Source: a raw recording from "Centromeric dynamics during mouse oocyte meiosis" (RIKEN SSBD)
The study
A collection of confocal time-lapses of mouse oocytes in meiosis, concerned with SUMO, PIAS ligases, Sgo2 and PP2A at centromeres, and with centromeric cohesion.

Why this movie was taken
It is one of several recordings of oocytes expressing mNeonGreen-PIAS(dn)-Rec8f-CENP-C, dominant-negative PIAS tethered to kinetochores through what is, by its name, a cleavable Rec8 fragment. A companion set uses a version named as non-cleavable (nc). The file name itself mentions only rec8f and cenpc; the construct is taken from the record's caption. Left panel: fluorescence, maximum projection of 10 planes 2.6 µm apart; green is mNeonGreen on the fusion, magenta is H2B-mCherry (chromosomes). Right panel: transmitted light, middle plane only. 160 frames, about 5.86 min apart, from 0 to 931.2 min; 0.119 µm per pixel, 30 µm field. The stage at the first frame and any treatment times are not recorded. Limits: whole-field jumps are probably the microscope re-centring; contrast is fixed per channel for this movie, so a weak channel may show mostly background; images are smoothed (gamma 0.8); bleaching is uncorrected; 3 frames are missing and black.
Question the movie was meant to answer (inferred from the record): where and when, if at all, is the green fusion signal seen relative to the chromosomes, and how do the chromosomes behave over the recording?

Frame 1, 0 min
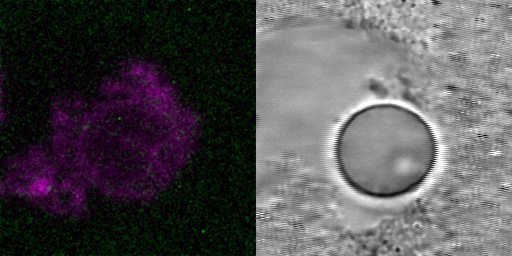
This is a fully grown mouse oocyte at the germinal vesicle stage, still in prophase I before meiotic resumption. The intact nucleus is the smooth region in transmitted light, bordered by granular cytoplasm, with a large, dense, spherical nucleolus about 12 µm across. H2B-mCherry reports loosely spread chromatin draped around the nucleolus, plus brighter clumps that are probably chromocentres of clustered pericentromeric heterochromatin; no condensed bivalents are visible.

In oocytes generally, Cdk1 activation breaks down the envelope, the bivalents condense and align on a spindle, and separase then cleaves arm Rec8 cohesin at anaphase I. Sgo2 and PP2A keep centromeric Rec8 uncleavable until meiosis II. The fusion should use CENP-C to bring dominant-negative PIAS to kinetochores, presumably disturbing local SUMO signalling. If its Rec8 fragment is separase-cleavable, as the name suggests, mNeonGreen-PIAS(dn) might leave kinetochores around anaphase I. That would depend on the fragment itself being cleaved there, despite nearby PP2A.

For now, mNeonGreen gives only background speckle and a few isolated points, one over the nucleolus and others outside the chromatin, with no convincing set of centromeric foci. The fusion may be scarcely expressed yet, or too weak to detect.

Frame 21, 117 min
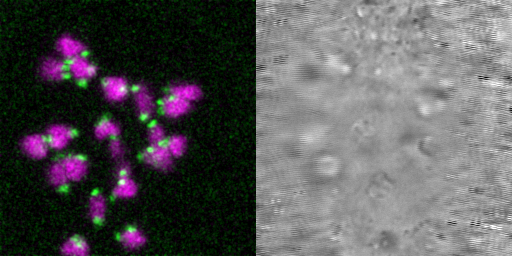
The oocyte has resumed meiosis and entered prometaphase I, presumably driven by Cdk1. The nucleus and nucleolus are still intact at 29 min. By 35 min, one frame interval later, the large nucleolus has gone and chromatin has drawn into threads, with at most a small nucleolar remnant at 41 min. The nuclear border then fades and is mostly lost by 47 min, so envelope breakdown probably falls between about 29 and 47 min. By 59 min H2B-mCherry marks compact bivalents, which then spread apart, probably pushed and pulled by the forming spindle.

mNeonGreen-PIAS(dn) first appears as faint foci on chromatin at 41 min, is already strong by 47 min and by 59 min sits at chromosome ends, as expected for CENP-C targeting to kinetochores of telocentric mouse chromosomes. New translation, stronger recruitment at meiotic entry, or both could explain this. By 117 min a few elongated bivalents carry foci at opposite ends, suggesting early biorientation, but there is no aligned plate. Homologues show no clear separation, consistent with arm cohesin still holding and separase inactive.

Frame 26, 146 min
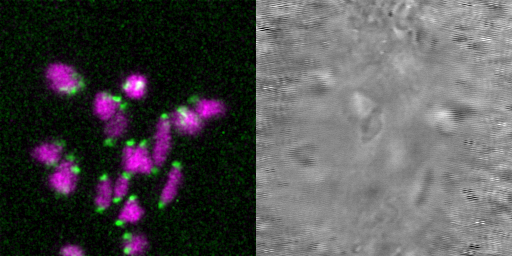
More bivalents are coming under tension from opposite sides, so the oocyte is still in prometaphase I but its spindle is probably becoming bipolar. At 117 min only a few short rods carried mNeonGreen-PIAS(dn) at both ends, about 3.5 µm apart. From 135 min longer rods emerge on one flank, and by 146 min several lie roughly parallel, the longest spanning about 5–6 µm between end foci. Kinetochore fibres pulling homologous kinetochores apart while arm cohesin resists would produce this stretch; tilting into the image plane could account for some of the gain.

Biorientation is uneven. Several outlying bivalents remain rounded or clumped, some with foci mainly on the side facing the group's interior, suggesting unbalanced attachment, and no plate has formed. Such gradual attachment is normal in mouse oocytes, which build spindles without centrosomes, so it need not reflect PIAS(dn). The fusion stays at kinetochores without clear loss, and no homologues clearly separate, giving no sign of separase activity.

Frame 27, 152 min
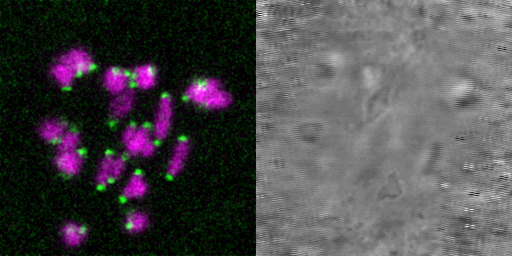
The oocyte remains in prometaphase I, with its established bivalents held under steady tension while peripheral ones keep repositioning. The two long parallel bivalents still carry mNeonGreen-PIAS(dn) at both ends, about 5–6 µm apart. They have not lengthened further, suggesting that arm cohesin is balancing the pull of the kinetochore fibres; a slight shortening of one may only be tilt.

The whole group and the cytoplasmic features in transmitted light shift together, so that is probably re-centring rather than chromosome transport. Relative to their neighbours, however, a rounded bivalent at one edge moves about 2 µm inward, and two short, doubly marked rods come to lie side by side, partly overlapping in projection. Kinetochore–microtubule pulling or motors on the chromosome arms could drive such moves, which may be early congression. No plate has formed, and kinetochore-bound fusion shows no clear loss, so separase activity remains unsupported.

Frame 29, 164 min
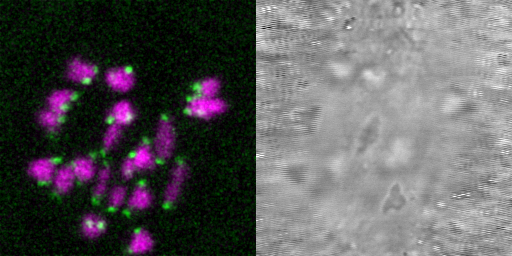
The oocyte is still in prometaphase I, and the non-bioriented bivalents now rearrange more than the stretched ones. By 158 min another central bivalent carries mNeonGreen-PIAS(dn) at both ends, about 5 µm apart, suggesting that fibres from both poles now pull its homologues. The two long parallel bivalents hold a similar length, so arm cohesin still appears to resist.

At the edge, a clump opens into an arc of rounded bodies, each keeping kinetochore foci; this looks more like bivalents untangling than homologues parting. Between 158 and 164 min one of two adjoining rounded bivalents apparently moves inward by about 4 µm, to overlap the end of the new rod. Kinetochore sliding or pulling along microtubules could move it this fast. The two short rods that overlapped at 152 min separate again, so that contact was transient.

Many outer kinetochores still face inward, perhaps attached laterally or to one pole. No plate has formed, and the fusion persists at kinetochores.

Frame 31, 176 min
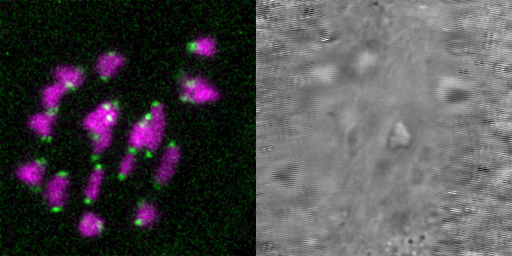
The oocyte is still in prometaphase I, and its bivalents are now gathering onto a shared axis. The rounded bivalent at the inner end of the lower-left clump leaves its neighbours by 170 min and by 176 min appears to merge, in projection, with the bodies over the central rod. Another from below seems to join the second central cluster, though overlap makes both tracks uncertain. Such moves of about 4 µm suit kinetochore transport along microtubules.

One bivalent left behind now carries mNeonGreen-PIAS(dn) at both ends, about 4 µm apart and roughly parallel to the other rods, so it has probably just bioriented. The established rods keep their direction, suggesting a stable spindle axis.

At the far flank, two adjoining bodies part from about 2.5 to 5 µm. Each keeps inward-facing foci, favouring neighbouring bivalents disengaging, but separating homologues cannot be excluded. Elsewhere homologues stay joined and the fusion stays at kinetochores, giving no sign of separase activity. A compact plate is still absent.

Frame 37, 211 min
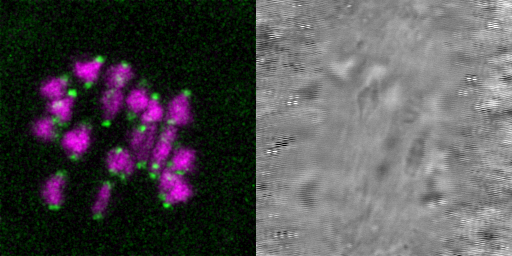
The oocyte is still in prometaphase I, but congression has picked up: the outlying bivalents are pulled back and the whole set compacts from about 24 to 19 µm across. At the far flank, the lower body resolves into two by 182 min. One carries mNeonGreen-PIAS(dn) on opposite sides by 193 min, as an intact bivalent would, so the earlier parting there was probably neighbours disengaging, not homologues separating. The last outlier seems to move about 5 µm inward between 193 and 199 min, a speed consistent with microtubule transport, though it merges in projection and its track is uncertain.

By 205 min most bivalents form a loose band crossing the rods' axis, likely a nascent plate, but by 211 min it is still ragged, with two bioriented rods behind and rounded bivalents on the near flank. About 18 resolvable bodies, close to the expected 20 bivalents, and persistent kinetochore fusion argue that arm cohesin still holds and separase is inactive.

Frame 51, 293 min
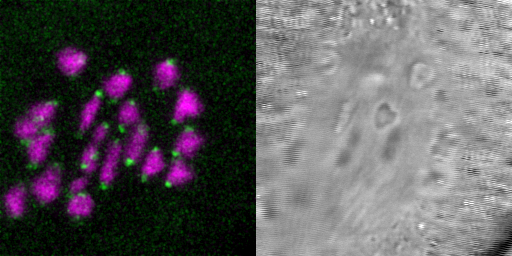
The oocyte is still in prometaphase I, and congression has faltered. The loose band at 211 min, which I read as a nascent plate, did not mature. Between 223 and 252 min several rounded bivalents end up well outside the central group, and by 281–293 min rounded bivalents surround a core of parallel rods. Unbalanced pulling, weak attachments or poor kinetochore–microtubule error correction could cause this. It resembles the chromosome belt described in normal early prometaphase, but about four hours after breakdown suggests slow alignment; PIAS(dn) is a possible cause, untested here.

Many outer bivalents carry mNeonGreen-PIAS(dn) at opposite ends near the rods' axis, so some may be bioriented without being centred. Faint parallel striations in transmitted light probably mark the spindle.

One thin core element resolves at times into two small bodies, either an overstretched bivalent or overlapping neighbours. Roughly 19 bodies still argue against wholesale homologue separation. Foci persist, though some are fainter, which bleaching or depth could explain.

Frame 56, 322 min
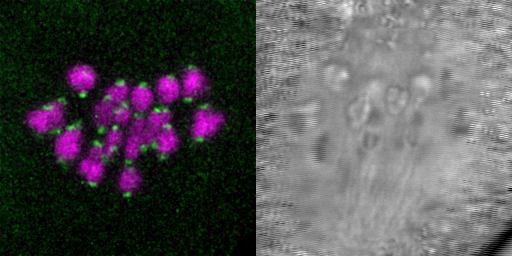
The oocyte is still in prometaphase I, but its bivalents are drawing together along the spindle axis again. The set shortens from about 20 to 15–16 µm along that axis while staying about 23 µm wide, as expected if chromosomes congress toward the equator without bunching sideways. Most shortening comes after 305 min, as bivalents on both sides close in and the central rods crowd into overlap. The rods and spindle-like striations keep their direction to within about 10°, so the spindle has not clearly turned and the shortening is not just a change of orientation within the image plane.

Several outer bivalents now carry mNeonGreen-PIAS(dn) at opposite ends, about 4 µm apart along the axis, suggesting biorientation before full alignment. The band remains ragged, so it may loosen as the earlier one did.

In the thin core element, the two bodies stay distinct through 316 min. The lower has foci at both ends, favouring two neighbours, though early homologue separation there remains possible. Elsewhere, bivalents look intact and kinetochore-bound fusion persists, giving no sign of separase activation.

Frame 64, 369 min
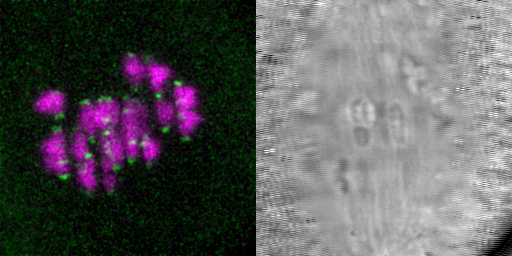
The oocyte is still in prometaphase I, but its spindle is now clearly bipolar and more bivalents lie along its axis. By 363–369 min, fine striations extend from both sides of the chromosomes. Rods and striations have turned together by roughly 30–40° since 322 min, mostly after 340 min, so the whole spindle is probably rotating inside the cell. Several bivalents on both flanks now appear as long parallel rods with mNeonGreen-PIAS(dn) at opposite ends, consistent with fibres from both poles pulling against intact arm cohesin.

Alignment remains unstable. The set narrows sideways from about 23 to 20 µm and reaches about 13 µm along the axis at 363 min, but by 369 min two poleward bivalents lie 2–4 µm farther out again, leaving an oblique band rather than a plate. Fluctuating attachments could cause this, although overlap makes their tracks uncertain.

A small, dim body on the opposite side persists from 346 min; it may be a bivalent near the edge of the stack or a separated homologue. There is no wholesale homologue separation, and kinetochore-bound fusion persists, so separase activity remains unsupported.

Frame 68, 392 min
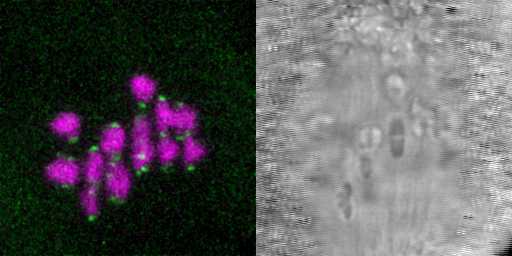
The oocyte is still in prometaphase I, and its bivalents again approach the equator without staying there. By 375 min the two poleward bivalents rejoin the group, which shortens from about 16 to 13 µm along the spindle axis. From 387 min it loosens, reaching about 17 µm by 392 min. One probable returnee moves poleward again, with its clearest mNeonGreen-PIAS(dn) focus facing the group. The outlying bivalent on the far side shows foci first on one face and then on another, suggesting that it rolls rather than being held from both poles. Weak or repeatedly corrected kinetochore attachments could explain both.

Other rods stay parallel to the spindle striations. Two lie end to end with foci between them as well as at the outer ends, favouring stacked bivalents over separated homologues.

Only about 12 bodies resolve at 392 min, probably through overlap or bivalents outside the stack. The dim body can no longer be followed. Kinetochore-bound fusion persists, and nothing indicates anaphase.

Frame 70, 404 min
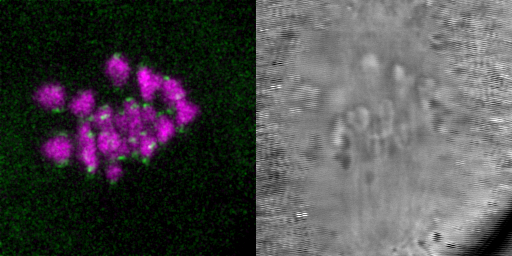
The oocyte is still in prometaphase I, with a crowded core of bivalents inside an incomplete ring of stragglers rather than a plate. The apparent spread along the spindle axis drops only from about 17 to 15 µm, so this is another partial gathering. About 16–17 bodies now resolve; the dimmer extra core bodies were probably overlapped or outside the stack at 392 min, since the oocyte edge shifts with the field, suggesting re-centring.

The two end-to-end rods shorten together from about 8 to 6 µm, keeping foci at their ends and junction. If these are the same pair, neighbours overlapping or tilting fits better than homologues separating. The probable poleward returnee now shows mNeonGreen-PIAS(dn) mainly on its outer face, so it may have turned, consistent with unstable attachment.

On the opposite side, a body under 2 µm wide has an outward-facing focus. It could be a separated homologue or one end of a bivalent partly hidden by the core. Kinetochore-bound fusion persists, without evidence for anaphase.

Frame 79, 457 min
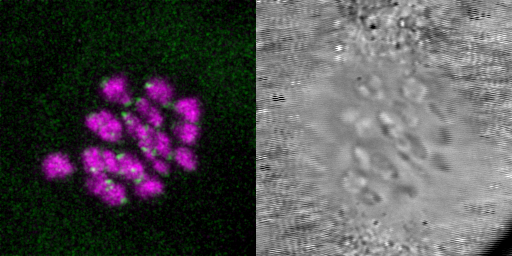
The oocyte is still in prometaphase I, and its whole spindle is turning while the bivalents fail to form a plate. The rods swing by roughly 40°, mostly after 410 min, and the peripheral bivalents appear to circle in the same direction. Chromosomes and spindle therefore probably rotate as one. The axis now points more nearly toward the visible cortex; actin forces could drive this, but no approach to the cortex is evident.

Of the two far-flank stragglers, one joins the group by 422 min. The other stays about 4 µm from its nearest neighbour, mainly to the side of the axis. Around 439–445 min bivalents ring an open gap on the opposite flank; this has narrowed by 457 min, and the set still spans about 15 µm along the axis. Attachments apparently support movement without stable alignment.

About 17–20 bodies resolve, so homologues show no wholesale separation. mNeonGreen-PIAS(dn) remains at kinetochores, though some foci look fainter, perhaps through depth or bleaching.

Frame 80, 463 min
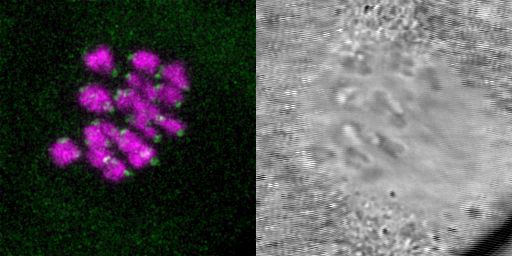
The oocyte is still in prometaphase I, with the bivalents now turning together and attachments probably improving on one flank. After allowing for the shared shift of chromosomes and oocyte edge, probably mostly re-centring, the peripheral bivalents circle in one direction and the rods tilt by roughly 10°. The spindle therefore probably continues to rotate, carrying the lone straggler with it.

On the flank facing the visible cortex, two rounded bivalents that stood apart draw toward the core. Each now appears to carry mNeonGreen-PIAS(dn) at both ends, about 3 µm apart along the rods' axis, which suggests new biorientation, though turning could simply have exposed the second foci. A neighbouring pair packs side by side.

The straggler still lies about 4 µm, centre to centre, from its neighbours, with foci on adjacent rather than opposite faces. The set still spans about 15 µm along the axis, so no plate has formed. Kinetochore-bound fusion persists without evidence of separase activity.

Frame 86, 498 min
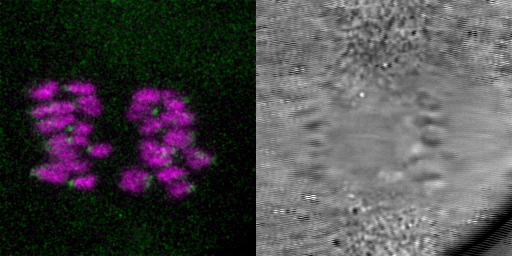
The oocyte has entered anaphase I: separase, presumably released by APC/C, has cut arm cohesin, and kinetochore fibres pull the homologues apart. Until 492 min the spindle turns by roughly another 25° and the bivalents draw together, their spread along its axis falling from about 15 to 12 µm. The lone straggler rejoins its neighbours. The final spread matches the roughly 12 µm reported for control mouse oocytes an hour before polar body extrusion [PMC12017502], so these bivalents do form a plate, uneven in outline, but only in the last minutes. By 498 min two groups lie about 12 µm apart, centre to centre, across a clear spindle midzone, so separation began abruptly within one frame interval.

Onset is about 7.5 hours after envelope breakdown, so the late alignment may have left little time between plate formation and anaphase. One small body trails in the group farther from the visible cortex; missegregation cannot be judged yet.

mNeonGreen-PIAS(dn) foci are distinct at 492 min, but by 498 min they are fewer and their contrast has roughly halved. Partial separase release is possible, but rapid movement, depth or bleaching could also weaken them. The remaining foci argue against complete release so far.

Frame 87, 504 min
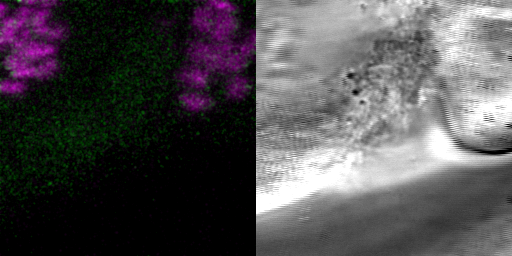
The oocyte is now in late anaphase I and has begun extruding its first polar body, so cytokinesis is following closely on homologue separation. The two H2B-mCherry groups move from about 12 to at least 20 µm apart, centre to centre; one is cut off by the field, so this is approximate. Such fast parting probably relies on spindle elongation (anaphase B), beyond pulling chromosomes toward the poles. The group nearer the visible cortex now lies within a rounded bulge, set off from the oocyte by a cleft where actomyosin is presumably constricting. Granular cytoplasm stays on the oocyte side of the cleft.

The trailing body is no longer evident in the visible midzone, so it has probably caught up, though part of each set is out of view after an apparent re-centring.

mNeonGreen-PIAS(dn) foci have lost more than half of their contrast since 492 min, leaving faint clusters on chromatin. In two companion oocytes with the non-cleavable version, foci keep their contrast through anaphase I, so chromosome motion alone is an unlikely cause here. This strengthens the case for separase-dependent release, though depth and clipping remain partial alternatives in this oocyte.

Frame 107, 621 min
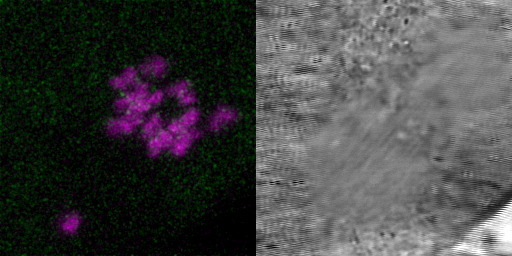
The oocyte has left meiosis I and, without visibly re-forming a nucleus, is building its meiosis II spindle, but the chromosomes have not aligned. The retained set packs into a compact mass from 521 to 562 min, as at telophase I. It then opens into an arc, one end of which sheds a lone body by 592 min, and by 597–603 min forms two rows, up to 20 µm long and roughly parallel to the spindle striations. By 621 min most chromosomes form a ragged cluster about 11 µm across, with one neighbour at its edge. The lone body lies about 13 µm from the nearest cluster member, near one end of the striated zone, so it may be at a pole.

It could be an unattached dyad or a single chromatid. Early loss of centromeric cohesion could cause such scatter, but so could normal prometaphase II; sister separation is not resolved.

mNeonGreen-PIAS(dn) is weakest at about 510–521 min, partly recovers as foci on the compact chromatin at 533–562 min, then fades to nearly nothing by 621 min. The recovery could be residual kinetochores crowding together, or newly made fusion binding once separase is inhibited again; the later fade could reflect dispersal of that crowded signal, turnover or bleaching.

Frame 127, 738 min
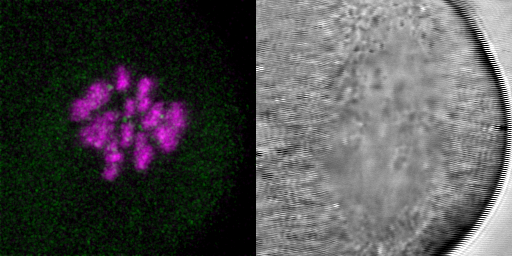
The meiosis II spindle gathers its chromosomes into a plate and then appears to tilt. At 638 min the lone chromosome is still about 11 µm out, near one pole. By 644 min it has moved about 6 µm toward the group, and at 650 min it has joined, roughly 1 µm per minute, as a working kinetochore would allow. From 650 to about 680 min all visible chromosomes form a band 13–14 µm long and only 6–8 µm thick, set across a striated spindle nearly 30 µm long, so the oocyte has reached metaphase II. The band loosens somewhat at 685–703 min and narrows again by 715 min.

Between 715 and 738 min it opens into a rosette about 12–13 µm across while its length hardly changes. The two clear half-spindles and their striations blur at the same time. A plate tilting toward an end-on view explains both better than loss of alignment, though some loosening is possible.

The spindle lies roughly parallel to the nearby cortex, as in mature mouse eggs [PMC8448345].

A few weak mNeonGreen-PIAS(dn) foci stand out by 697–738 min, some between small end-to-end bodies. Mouse dyads with joined sister centromeres could look like this, but separated chromatids cannot be excluded. Residual or newly made fusion could explain the foci. No anaphase II is visible.

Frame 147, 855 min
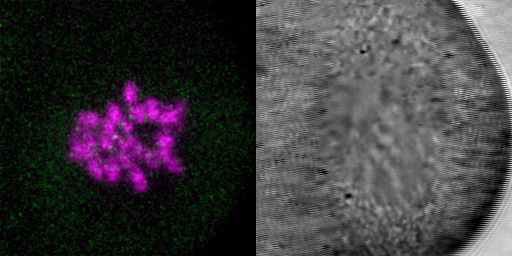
The oocyte remains in meiosis II about six hours after anaphase I began, and its chromosomes keep changing their apparent arrangement, most simply as a plate seen at a changing oblique tilt. The set loosely splits in two by 756 min, regathers by 779 min, spreads into oblique rods around 814 min and is a ragged cluster again by 855 min. Through all this it stays about 13 µm long and 9–11 µm across, never again as thin as the band seen edge-on earlier. The clear spindle zone has shortened from nearly 30 µm to about 17 µm and no longer shows two distinct half-spindles, as expected when the axis tips out of the image plane.

Streaks return within the spindle zone by 855 min, so the view is probably not fully end-on, though some streaks could be chromosome arms. Local rearrangement by microtubules, weakened centromeric cohesion or imaging stress could add to the apparent reshaping.

Roughly 17–20 bodies resolve at 837 min, near the 20 dyads expected and against wholesale chromatid separation, although overlap could hide some. No anaphase II is visible, consistent with the Emi2-dependent arrest known in mouse eggs.

The mNeonGreen-PIAS(dn) foci of 738 min fade to scattered, barely detectable specks, so any kinetochore-bound fusion is near the detection limit.

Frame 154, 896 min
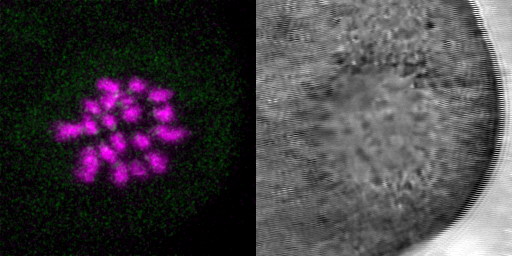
The meiosis II spindle tilts to a nearly end-on view, so the chromosomes now appear as a plate seen from its pole. Until 867 min oblique rods still follow the spindle striations. From 878 min the bodies spread apart and the set becomes a rosette about 16 by 13 µm by 896 min, several outer chromosomes pointing outward. The granule-poor spindle zone changes with it, from long and streaked to rounder, about 13–15 µm across, and speckled. Many of its dark spots match the chromosomes closely, so much of the set lies near the single transmitted-light plane, as a face-on plate would. Projection still hides whether every chromosome sits at the equator.

About 19–20 bodies now resolve, close to the 20 dyads expected, so most sisters probably remain joined at their centromeres; chromatids stacked in depth cannot be excluded. No anaphase II is visible, consistent with continued arrest. mNeonGreen-PIAS(dn) leaves only faint, shifting specks, so any kinetochore-bound fusion remains near the detection limit.

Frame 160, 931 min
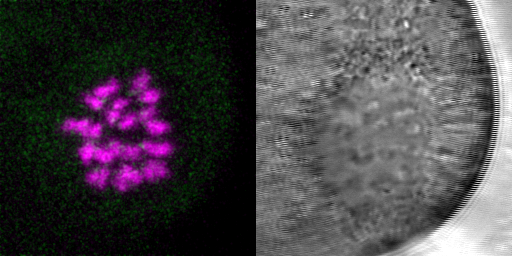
The recording ends with the oocyte still in meiosis II, about seven hours after anaphase I began and with no sister separation evident. The chromosomes regroup gradually from a rosette into rough rows, as the set changes from about 16 by 13 µm to 13 by 14–15 µm. It stays nearly as broad as it is long, and the clear spindle zone stays round with no half-spindles, so the plate is still probably seen close to end-on. By 931 min faint bands in the spindle zone run parallel to the rows; they may be the chromosomes themselves, although a slight tilt with fibres coming into view is possible.

A gap between two subgroups, already hinted at in the rosette, becomes clearer but stays only about 2 µm wide, too small and slow for anaphase II. About 18–20 bodies still resolve, consistent with mostly intact dyads and Emi2-dependent arrest.

mNeonGreen-PIAS(dn) remains at barely detectable specks, never regaining its bright meiosis I foci. That fits release around anaphase I, but bleaching or turnover could contribute; cleavage itself is not shown.

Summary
The oocyte starts in prophase I, with an intact nucleus and nucleolus until 29 min. The nucleolus is gone by 35 min and the nuclear border mostly lost by 47 min, presumably through Cdk1, and H2B-mCherry chromatin condenses into bivalents. mNeonGreen-PIAS(dn) appears on chromatin at 41 min and marks bivalent ends brightly by 59 min. Kinetochore fibres probably stretch the bivalents against arm cohesin, so doubly marked rods become more common from 117 min. The set gathers and loosens repeatedly while its spindle turns, and narrows to a plate, about 12 µm along the axis, only just before anaphase.

Anaphase I begins between 492 and 498 min. Homologues part abruptly, presumably after APC/C activates separase, and polar body extrusion is under way by 504 min. The retained chromosomes compact, then open and enter meiosis II without visibly re-forming a nucleus. A lone chromosome rejoins the group between 638 and 650 min, and a metaphase II plate forms across a long spindle. The spindle then appears to tilt, so the plate is seen obliquely and by 896 min nearly end-on. No anaphase II is visible by 931 min, consistent with Emi2-dependent arrest.

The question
The movie largely answers where and when the fusion is seen: mNeonGreen-PIAS(dn) marks the bivalent ends expected to carry kinetochores from 59 to 492 min (176 and 392 min are good examples), but not the prophase nucleus at 0 min. Its foci dim slowly through meiosis I, and so do those of the non-cleavable version, so bleaching or turnover probably causes that part. Their contrast then halves within one frame at anaphase I and falls to about a third by 510–521 min. It partly recovers on compact chromatin at 533–562 min, and only specks remain at 931 min. Two other oocytes with this fusion show a similar sharp drop, while two with the non-cleavable version keep their foci through anaphase I. This supports separase-dependent release, although cleavage itself is not shown and the partial recovery needs explaining. Chromosome behaviour is clear for homologue separation and metaphase II plate formation, less so for sister cohesion.

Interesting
1. The bivalents form a plate only minutes before anaphase I, about 7.5 hours after envelope breakdown. An hour before polar body extrusion they still spread over about 15–17 µm, against about 12 µm in published control oocytes [PMC12017502]. PIAS(dn) may weaken error correction, or this may be ordinary variation. I am fairly confident of the late alignment, not its cause. Uninjected oocytes and oocytes with the fusion lacking PIAS(dn), with Mad2 imaging and chromosome counts, would test this; the nc fusion also carries PIAS(dn).

2. The meiosis I chromosomes and spindle rotate together by more than 100° in the same sense, about 30–40° between 322 and 369 min and the rest after about 404 min, up to anaphase. Cortical or cytoplasmic actin could drive this. Rotation is secure, its driver a guess. Labelling tubulin and actin, then inhibiting actin, would test it.

3. The fusion partly returns to compact chromatin after its sharp loss, in this oocyte and in two others with the same fusion. New fusion may bind once separase is inhibited again, or surviving foci may simply crowd together. Confidence in the recovery is moderate, in its cause low. Blocking translation at anaphase I, or photoconverting the old fusion, would separate these.

